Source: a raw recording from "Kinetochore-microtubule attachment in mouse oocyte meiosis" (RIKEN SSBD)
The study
The authors ask how the attachment of kinetochores (the sites on chromosomes that bind spindle microtubules) to microtubules is regulated over time and space during meiosis I in mouse oocytes, looking at Aurora B/C kinases and the phosphatase PP2A.

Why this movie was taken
It is one of a set of recordings of oocytes expressing different PP2A regulatory subunits (B55, B56 or PR72), each fused to three mEGFPs, apparently so that their locations can be compared. Here the subunit is B55, according to the folder name. Left panel: fluorescence, green for the B55 fusion and magenta for H2B-mCherry (chromosomes), a maximum projection of 17 confocal planes 1.5 µm apart, so depth is lost. Right panel: transmitted light, middle plane only. Field 30 µm, 0.068 µm per pixel; 57 frames about 15 min apart, 0 to 839.2 min. The meiotic stage at the first frame is not recorded, and no treatment is mentioned. Images are smoothed, with gamma 0.8 and one fixed contrast per channel, so a weak channel can show mostly background. Bleaching is uncorrected. Jumps of the whole field are probably the microscope re-centring on the chromosomes. Kinetochores and microtubules are not labelled separately.

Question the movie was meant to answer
Where is the B55 fusion relative to the chromosomes, and does this change over time?

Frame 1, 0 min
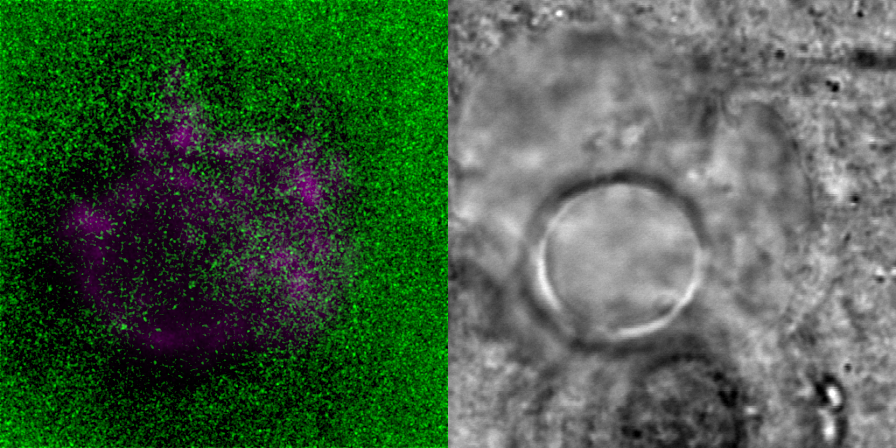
This mouse oocyte still has the nucleus of meiotic prophase I, the germinal vesicle (GV), or is only just beginning to dismantle it. Its large, smooth nucleolus, about 11 µm across, is intact inside a region free of cytoplasmic granules. H2B-mCherry marks chromatin hugging part of the nucleolar surface and spreading in patches through the surrounding nucleoplasm, so separate condensed bivalents have not yet formed.

In such oocytes, Cdk1 activation normally triggers envelope breakdown. Bivalents, the paired homologous chromosomes, then finish condensing and attach to spindle microtubules, and anaphase I sends one homologue of each bivalent into a small polar body. Aurora B/C kinases destabilise wrong attachments, and PP2A reverses phosphorylation. The regulatory subunit steers PP2A to its substrates, so the location of B55 suggests where this form could act.

The B55 fusion is now mainly cytoplasmic and depleted from the nuclear region, probably because an envelope still keeps it out. The speckled signal over some chromatin could be cytoplasm above or below the nucleus, added by the projection, or noise, so it does not show chromosome binding. The granule-free region has an irregular edge, which may mean that breakdown is near, but one frame cannot establish this. Later frames can test whether B55 reaches the chromosomes once that barrier goes.

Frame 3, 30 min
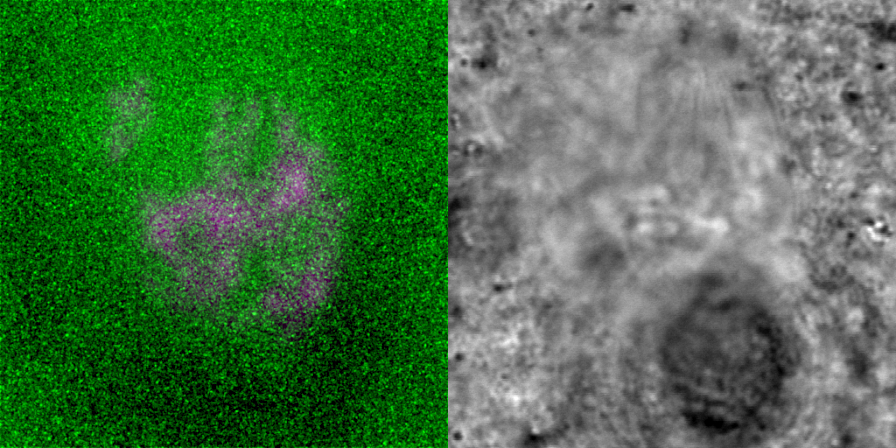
The oocyte has undergone germinal vesicle breakdown, and B55 now has access to the chromosomes. At 15 min the nucleolus was still intact, with chromatin around it and B55 excluded, so the irregular edge at 0 min did not mean that the nucleus was already open. By 30 min the nucleolus is gone and the fusion fills the former nuclear area. Its three mEGFPs make it too large to diffuse readily through nuclear pores, so rapid entry probably reflects loss of the envelope barrier, normally driven by Cdk1 phosphorylating lamins and pore proteins.

B55 is even brighter there than in the granular cytoplasm, probably because fewer organelles occupy that space. It does not outline the H2B-mCherry masses, so this is access rather than evidence of chromosome binding.

With the nucleolus dissolved, chromatin has lost its rim arrangement and lies in loose, blurred clumps, one apart from the rest. Individual bivalents are not resolved. The fine striations in the cleared zone could be microtubules or folded membrane remnants; transmitted light cannot distinguish them.

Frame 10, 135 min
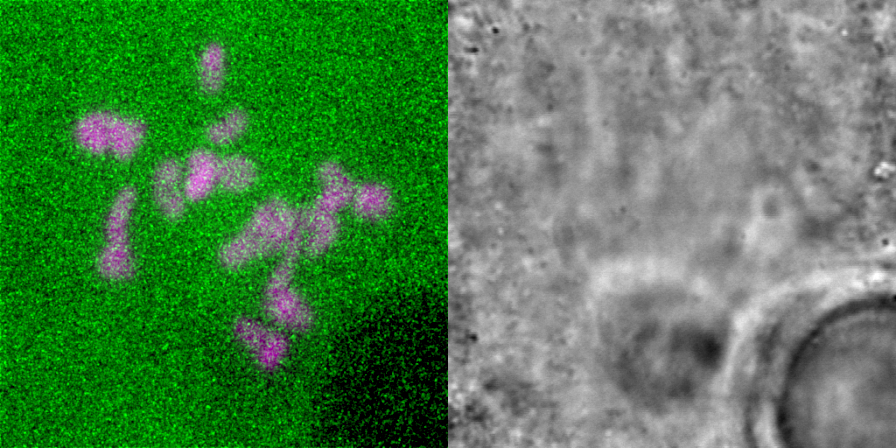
The oocyte has condensed its chromatin and entered prometaphase I. By 45 min the loose clumps have gathered into one dense mass with a single outlier, as condensin normally compacts bivalents. That mass resolves into lumps by 60 min, and by 90 min the bivalents have spread over about 20 µm, many of them separately visible. Such dispersal probably reflects pushing by a growing microtubule ball, though microtubules are unlabelled. From 90 to 135 min the bivalents keep shifting without forming a metaphase plate. The elongated ones could be under early microtubule pulling or simply seen side-on.

B55 has lost its distinct pool over the former nucleus by 45 min. Its signal then rises throughout the cytoplasm until about 105 min, from newly made fusion or a change in focal depth, and by 135 min it is only modestly brighter among the chromosomes than farther out. It forms no spots or coats on the bivalents, and is slightly dimmer on them than between them, although a faint kinetochore-bound fraction could hide in this soluble background. The fusion is depleted around a smooth, sharp-rimmed sphere beside the chromosomes, probably an oil droplet left by injection; it persists and lacks chromatin, unlike a nucleolus.

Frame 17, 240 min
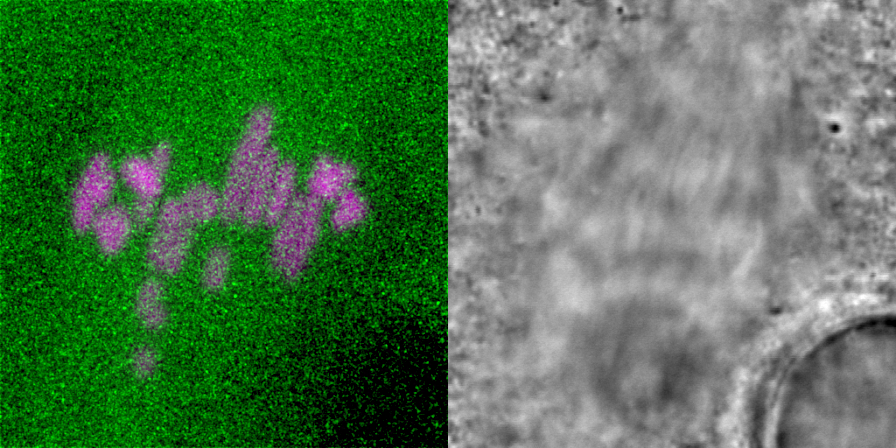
The oocyte's bivalents are now being organised by what is probably a bipolar spindle, moving from scattered prometaphase toward a metaphase I plate. At 150 min they still lay widely dispersed, but by 165 min several had stretched side by side along one axis. Between 180 and 225 min most gathered into a loose band 20–23 µm wide, with the long bivalents lying across it. This shared orientation makes opposing pulls on homologous kinetochores likelier than the chance side-on view allowed at 135 min. From 210 min, faint fibres run along the same axis through a granule-poor zone, consistent with bundled microtubules.

Congression is incomplete: the outliers on one side are gone by 225 min, while small chromatin bodies lie off the opposite side at 225 and 240 min. Attachments there may still be changing, but the movie cannot show this.

B55 remains diffuse, with no spots or coats; it is about a tenth dimmer on the bivalents than in the gaps between them. Its overall signal falls steadily through this interval, continuing a decline that began after about 105 min, while H2B-mCherry stays constant. That gradual, channel-specific loss fits bleaching or slow protein loss better than a focus shift.

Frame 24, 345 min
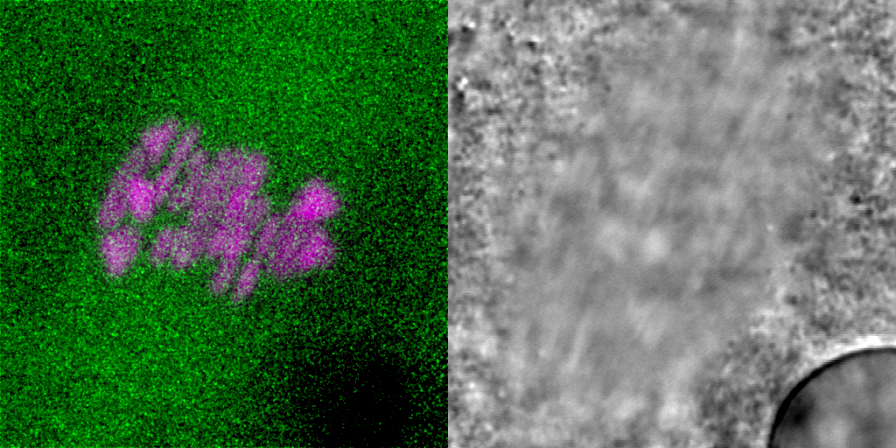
The oocyte's bivalents are congressing into a metaphase I plate, probably because opposing microtubule pulls and chromosome-arm pushing are bringing laggards to the spindle equator. Two small chromatin bodies lay off the band at 240 min, but only one at 255 min. It moved closer by 300 min and could no longer be told apart from the band at 315 min. Another bivalent protruded on the opposite side at 315 min and was back in line by 345 min, so bivalents were still shifting along the axis. The band has narrowed from about 20 to 16 µm, and its members are drawn out in parallel, which fits tension between homologous kinetochores. They have not separated, so anaphase has not begun.

B55 now forms two broad bright areas, one in each half of the granule-poor spindle zone, with a dimmer band across the plate. The dip is slight at 285 min and reaches about a quarter to a third by 345 min. B55 is dimmer on the bivalents than between them, so packed chromosomes probably displace it; there are no spots or coats. Organelle exclusion could explain the bright half-spindles, as in the former nucleus: in C. elegans oocytes even an inert tetrameric GFP concentrates there (PMC11222656). Weak spindle association is also possible but untested here.

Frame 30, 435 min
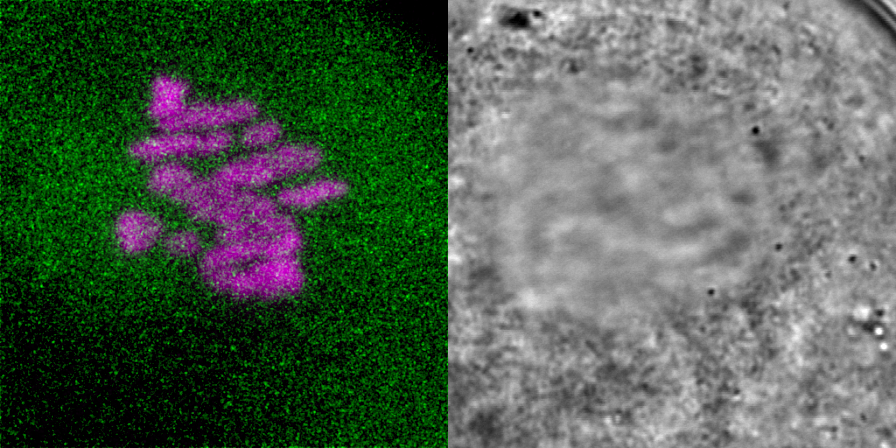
The oocyte stays in metaphase I while its spindle probably migrates toward the cortex, which normally positions anaphase for a small polar body. The oil droplet leaves the field after 375 min and the cell edge appears at 420 min, nearer by 435 min. Because the microscope follows the chromosomes, this suggests that they are moving through the cytoplasm; the edge appears roughly where the spindle axis pointed, consistent with pole-first migration, which in mouse oocytes depends largely on F-actin. Rotation of the whole oocyte could contribute.

The bivalents remain parallel and stretched, so opposing pulls persist without homologue separation. Their shared axis turns slowly until 405 min, then by roughly 30° between 420 and 435 min, when the granule-poor zone also looks shorter and rounder, probably because the spindle turned and tilted out of plane, though shortening is possible. One rounded chromatin body lies off the band, through incomplete alignment or projection of a tilted plate.

B55 still shows no bivalent spots or coats. Its two bright areas stay on either side of the plate and turn with the bivalents, so the pattern belongs to the spindle rather than to a fixed part of the cytoplasm. At 435 min B55 is about a third dimmer over the plate than in the half-spindles, which fits displacement by chromosomes; organelle exclusion and weak spindle association both predict the bright flanks.

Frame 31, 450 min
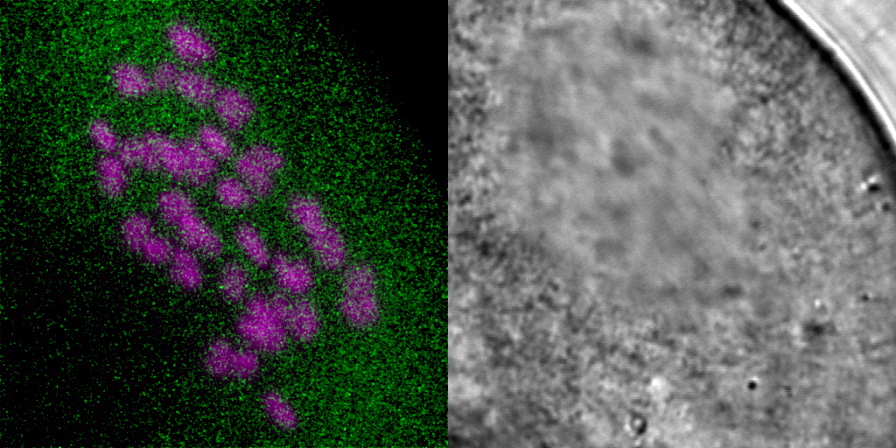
The oocyte has probably entered anaphase I, with its homologous chromosomes coming apart. The long, parallel bivalents of 435 min have given way to roughly 25 to 30 shorter bodies, more than the 20 bivalents a mouse oocyte starts with. They are spread over about 28 µm along the spindle axis instead of about 15 µm, while total H2B-mCherry is nearly unchanged, so both homologue sets should still be in view. Normally APC/C activation frees separase, which cleaves arm cohesin and so releases the chiasmata that resisted opposing pulls. Two separate groups have not formed, and some bodies still lie in end-to-end pairs, so separation looks early or uneven. Tilt alone would not readily explain the higher count, though overlap makes it approximate.

The granule-poor zone is again elongated but has turned by roughly 50° since 435 min and now runs roughly parallel to the cortex, which has come closer. That weakens my earlier pole-first reading: the spindle may have approached side-on or rotated.

B55 remains diffuse between and around the separating chromosomes, with no spots or coats, so anaphase onset brings no visible recruitment. The marked dip over the metaphase plate has largely gone as the chromosomes spread out.

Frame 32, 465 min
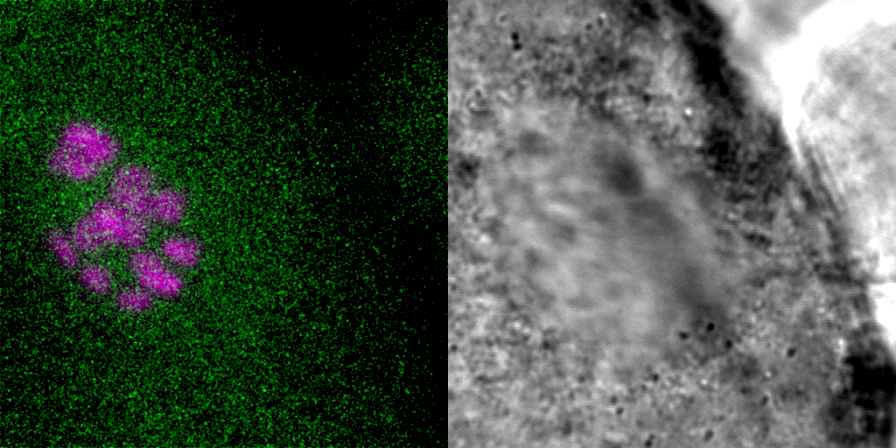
The oocyte has probably completed much of anaphase I and is extruding, or has just extruded, its first polar body. A granular body containing B55 now presses against its cortex, where none was visible at 450 min; its close contact makes a neighbouring oocyte unlikely. Only about ten chromatin clumps remain in view, within roughly 13 µm, instead of 25 to 30 bodies spread over 28 µm. Their total H2B-mCherry signal is about half that at 450 min, as expected if one homologue of every bivalent has left. The match is approximate because overlap in depth hides some signal. The visible part of the polar body contains no H2B-mCherry, so the other set presumably lies outside the field or imaged depth, and exact chromosome numbers cannot be checked.

The separation itself fell between frames, as did any spindle rotation that would have directed one set outward. Normally actomyosin then pinches off the small cell. A granule-poor zone persists around the retained chromosomes, which could be remaining anaphase spindle or early meiosis II reassembly.

B55 enters both compartments yet still shows no chromosome coats or spots.

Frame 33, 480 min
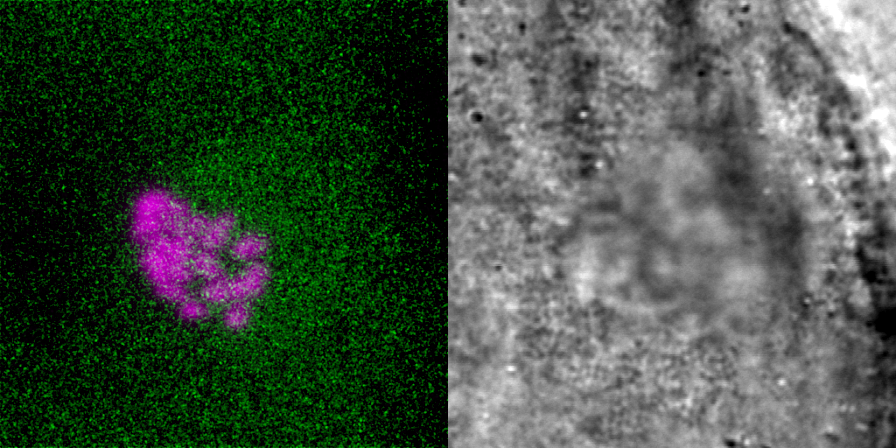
The oocyte is probably in telophase I or the start of meiosis II, its retained chromosomes drawing together after homologue separation. The roughly ten clumps of 465 min have tightened from about 13 to 11 µm in length and now merge on the side facing away from the cortex into a dense mass, with lumps on the cortical side. Their total H2B-mCherry has not changed, so they have clustered rather than lost members. Shortening spindle microtubules would normally cluster a segregated set this way, although overlap in depth could also make it look denser.

The granule-poor zone extends from the chromosomes toward the cortex, which would fit residual spindle midzone between the two sets. B55 is brighter over this zone and still makes no distinct chromosome coat or spots. In mitotic cells PP2A-B55 helps rebuild nuclei at exit; here nothing resembles a new nucleus excluding the fusion, as expected when oocytes pass directly between meiotic divisions.

The presumed polar body is no longer recognisable, perhaps because the field shifted, so extrusion remains unconfirmed.

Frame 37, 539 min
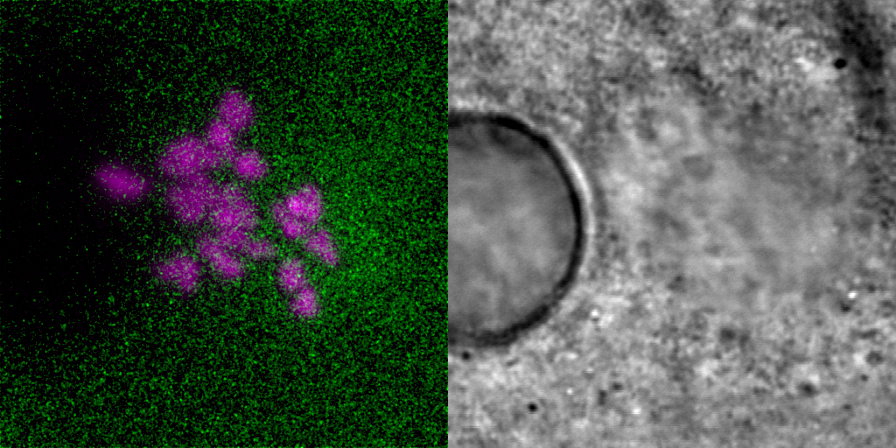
The oocyte has probably begun prometaphase II, loosening the chromosomes it kept so that they can be captured again. The cluster lengthens from about 11 to 13 µm by 510 min, visibly loosens by 524 min, then spreads to about 17–18 µm by 539 min as roughly 15 lumps, some touching or overlapping. No new nucleus has formed, which fits direct passage between meiotic divisions: Cdk1 activity normally rises again and microtubules rebuild a spindle, probably pushing chromosomes apart here. No plate has formed, and sister-chromatid pairs cannot be identified.

A separate H2B-mCherry mass reaches the field corner at 524 min, more than 20 µm from the centre of the retained set. It may be the missing homologue set, supporting anaphase I, although it is not visibly inside a polar body.

The oil droplet comes to lie beside the chromosomes while the cell edge recedes from view, so the set may have moved inward, or the oocyte rotated.

B55 is displaced by the droplet and remains brightest in the granule-poor zone on the chromosomes' far side, again without distinct spots or coats.

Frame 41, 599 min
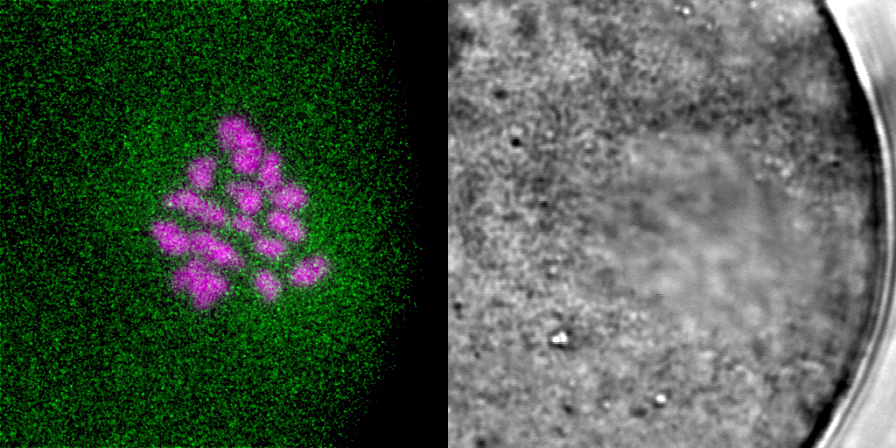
The oocyte is drawing its chromosomes back into a band, probably on a rebuilt bipolar spindle. At 554 min they scatter over about 22 µm and one lies far from the rest; by 569 min it is closer, and by 584 min it has joined a band 8 µm deep. Fibres running across that band through the granule-poor zone at 569 min probably are bundled microtubules, suggesting that kinetochore pulling and arm pushing drive congression.

By 599 min roughly 16–18 compact bodies spread over 12–13 µm while the clear zone looks rounder. B55 agrees with a change of view: its brightest area lay about 6 µm to the cortical side of the band at 584 min, like a half-spindle seen from the side, but largely overlies the chromosomes at 599 min. The spindle has therefore probably tilted, exposing the plate's face, though alignment could be loosening. The count fits about 20 meiosis II chromosomes, but overlap leaves it approximate. The cortex now in view shows no polar body, so its extrusion remains unproven.

The droplet has left the field as the cortex came closer, suggesting outward spindle movement or oocyte rotation. B55 makes no chromosome coats or spots, being slightly dimmer on the chromosomes than between them.

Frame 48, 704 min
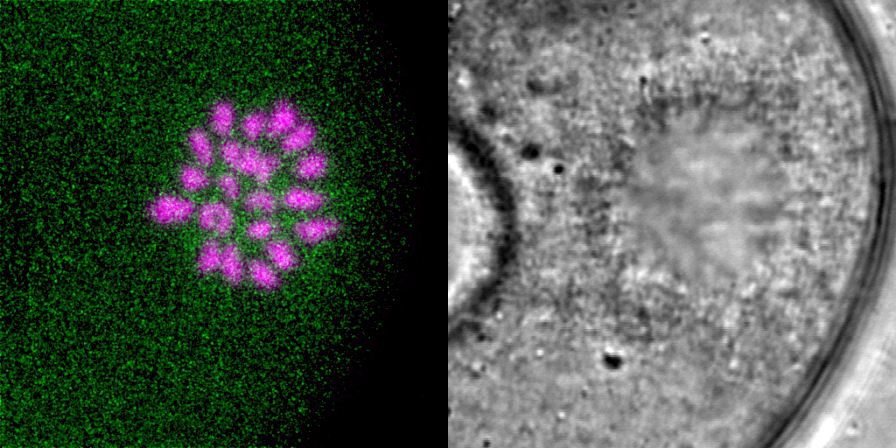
The oocyte is probably holding a metaphase II plate, now seen face-on along the spindle axis. Its chromosomes resolve into roughly 20 compact bodies in a rosette about 13 µm across, over a round, granule-poor zone that would be the spindle in cross-section. The count matches one retained set of homologues. Twenty bivalents would give the same number, but these lack the stretched form of 435 min, and about half the H2B-mCherry signal left at anaphase. The rosette lasts about 100 min with only small shifts, making the loosening considered at 599 min less likely; because the projection hides plate depth, incomplete alignment remains possible. Such persistence fits metaphase II arrest, normally maintained by Emi2 inhibiting APC/C, and no sister separation is visible.

The spindle stays near the cortex, with granular cytoplasm between them. The oil droplet reappears without a matching cortical retreat, so it was a poor landmark for my earlier movement inferences.

B55 over the chromosomes is about as bright as at 599 min, now gathered into a round patch centred on them, while the cytoplasm outside is much dimmer. Looking down the spindle would superimpose both half-spindles on the plate this way. B55 is equally bright on the chromosomes and between them, so the patch is not a chromosome coat, and there are no spots.

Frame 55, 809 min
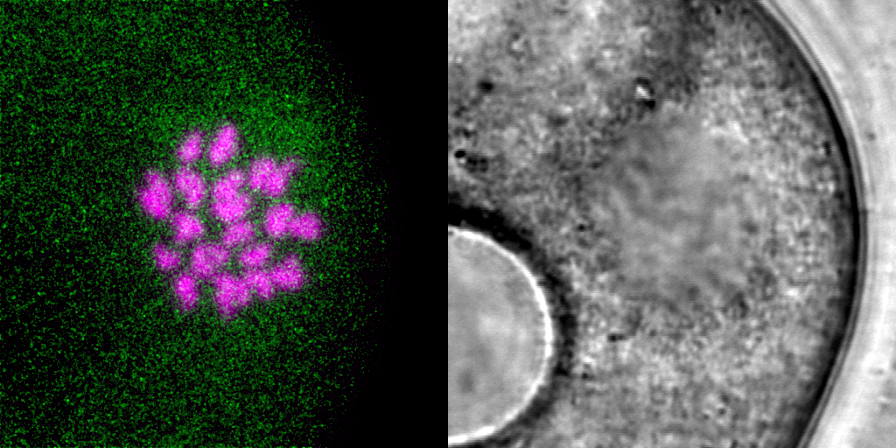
The oocyte is probably still arrested in metaphase II, with its spindle now tilted. The chromosomes hold a stable rosette of about 20 bodies through 749 min. By 779 min they have changed arrangement, several overlapping, and no longer form so regular a rosette, yet they stay within about 13 µm and do not split into two groups. Sister chromatids therefore show no sign of anaphase II, more than three hours after the compact plate formed, as expected without fertilisation or activation. Partial loss of alignment could also disturb the rosette.

B55 supports tilt: its brightest area, centred on the chromosomes at 749 min, moves about 3 µm toward one flank by 779 min and stays there through 809 min. At 794 min the granule-poor zone also extends that way, as if half the spindle now projects beyond the plate. Organelle exclusion still explains this enrichment as well as spindle binding does. The chromosomes themselves gain no coats or spots of B55.

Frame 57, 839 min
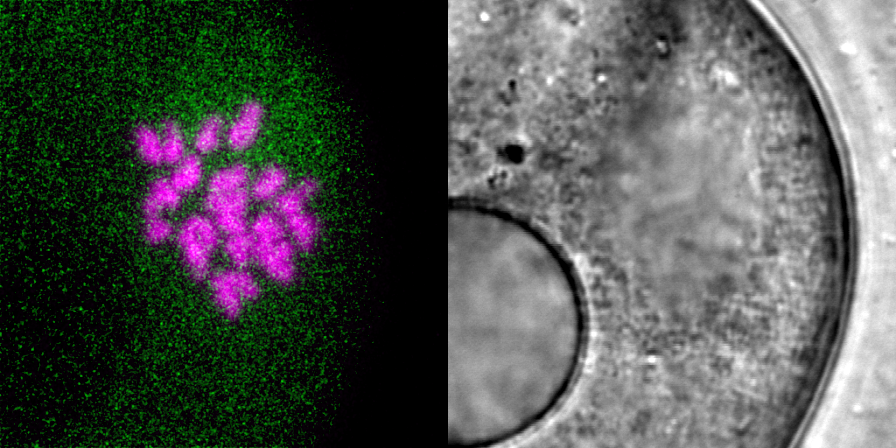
The oocyte probably remains in metaphase II as its spindle tilts further, showing more of the chromosomes' sides. At 809 min about 20 compact bodies still stand mostly apart; by 824 min several look longer and overlap, and by 839 min they cover about 15 by 12 µm. The granule-poor zone also lengthens roughly parallel to the cortex, which fits tilt, although the droplet's altered rim shows that the focal plane shifted too. Four or five chromosomes now lie slightly apart from the rest. Such an uneven split is not convincing anaphase II; partial loss of alignment remains possible.

B55's brightest area has moved further along the same flank, to nearly 5 µm from the centre of the chromosomes, and B55 is again dimmer on them than between them, without coats or spots. Across the movie, B55 is kept out of the nucleus, gains access at envelope breakdown, then follows the granule-poor spindle zone, flanking the plate when the metaphase I spindle is seen side-on. Diffuse PP2A-B55 could still act near kinetochores, but no concentration there is detectable at any stage. Nor does location report activity: during M phase Greatwall normally restrains PP2A-B55 through ENSA and ARPP19 (PMC9465306). Organelle exclusion could explain the spindle-zone enrichment.

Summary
The oocyte dismantles its nucleus, bi-orients its homologous chromosomes, segregates them, and passes directly into a second division without rebuilding a nucleus. B55, which steers PP2A to substrates, is kept out of the nucleus until envelope breakdown between 15 and 30 min. Chromatin then condenses, and by 90 min the bivalents have scattered over about 20 µm. From 165 min they align in parallel, probably under opposing microtubule pulls, and by 345 min they form a tighter metaphase I band. Anaphase I probably begins between 435 and 450 min, when stretched bivalents give way to about 25–30 shorter bodies over 28 µm. By 465 min only about ten clumps remain in view, carrying about half the earlier H2B-mCherry signal, as expected once homologues part. They cluster by 480 min, then loosen and scatter between 524 and 554 min. They regain a band at 584 min and form a rosette of about 20 bodies by 704 min, consistent with metaphase II. No anaphase II is seen by 839 min, which fits the arrest normally maintained without fertilisation. Microtubules are unlabelled, and polar body completion was not confirmed.

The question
The movie answers this partly. B55 does change location relative to chromosomes: it is depleted from the nuclear region at 0 min and fills it by 30 min. Thereafter it surrounds the chromosomes diffusely. From about 285 min it is brighter in both halves of the granule-poor spindle zone than over the plate, the dip reaching about a third by 435 min, and the two bright areas turn with the spindle. In face-on metaphase II the signal forms one patch over the rosette, equal on and between chromosomes. No chromosome coats or kinetochore-like spots appear in metaphase I (345–435 min), at anaphase (450 min) or later (465, 599, 839 min). The gain of access is clear, as is the absence of strong chromosome enrichment. Spots below about a third of the local signal would be lost in noise and projection, no kinetochore marker or expression control is present, and location does not report phosphatase activity.

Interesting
First, B55 brightens where granules are sparse, both over the former nucleus at 30 min and around later spindles. Organelle exclusion probably explains this: in C. elegans oocytes an inert tetrameric GFP behaves similarly (PMC11222656). Confidence is only low to moderate, because another B55 oocyte and a PR72 oocyte from the same set are instead dimmer around their metaphase I chromosomes, so depth or cell-to-cell differences matter. Compare B55 with inert 3mEGFP in the same oocyte at equal depth, depolymerise microtubules, and measure recovery after photobleaching.

Second, chromosomes seem to regain a band much faster in the second division: about 30 min after their widest scatter at 554 min, against about two hours from 90 min to a loose band and more than four to a tight one in meiosis I. Residual microtubules or more mature kinetochore attachments could help. Confidence is moderate, because tilt affects apparent alignment. Track kinetochores and microtubules in 3D, with Aurora B/C inhibition.

Third, the separated homologue set was never seen inside a polar body, and an H2B-mCherry mass lay over 20 µm from the retained chromosomes at 524 min. The halved signal supports segregation, but the mass could be a polar body set or a set retained after failed extrusion; confidence is low. Image whole oocytes with membrane and kinetochore markers, then count chromosomes.

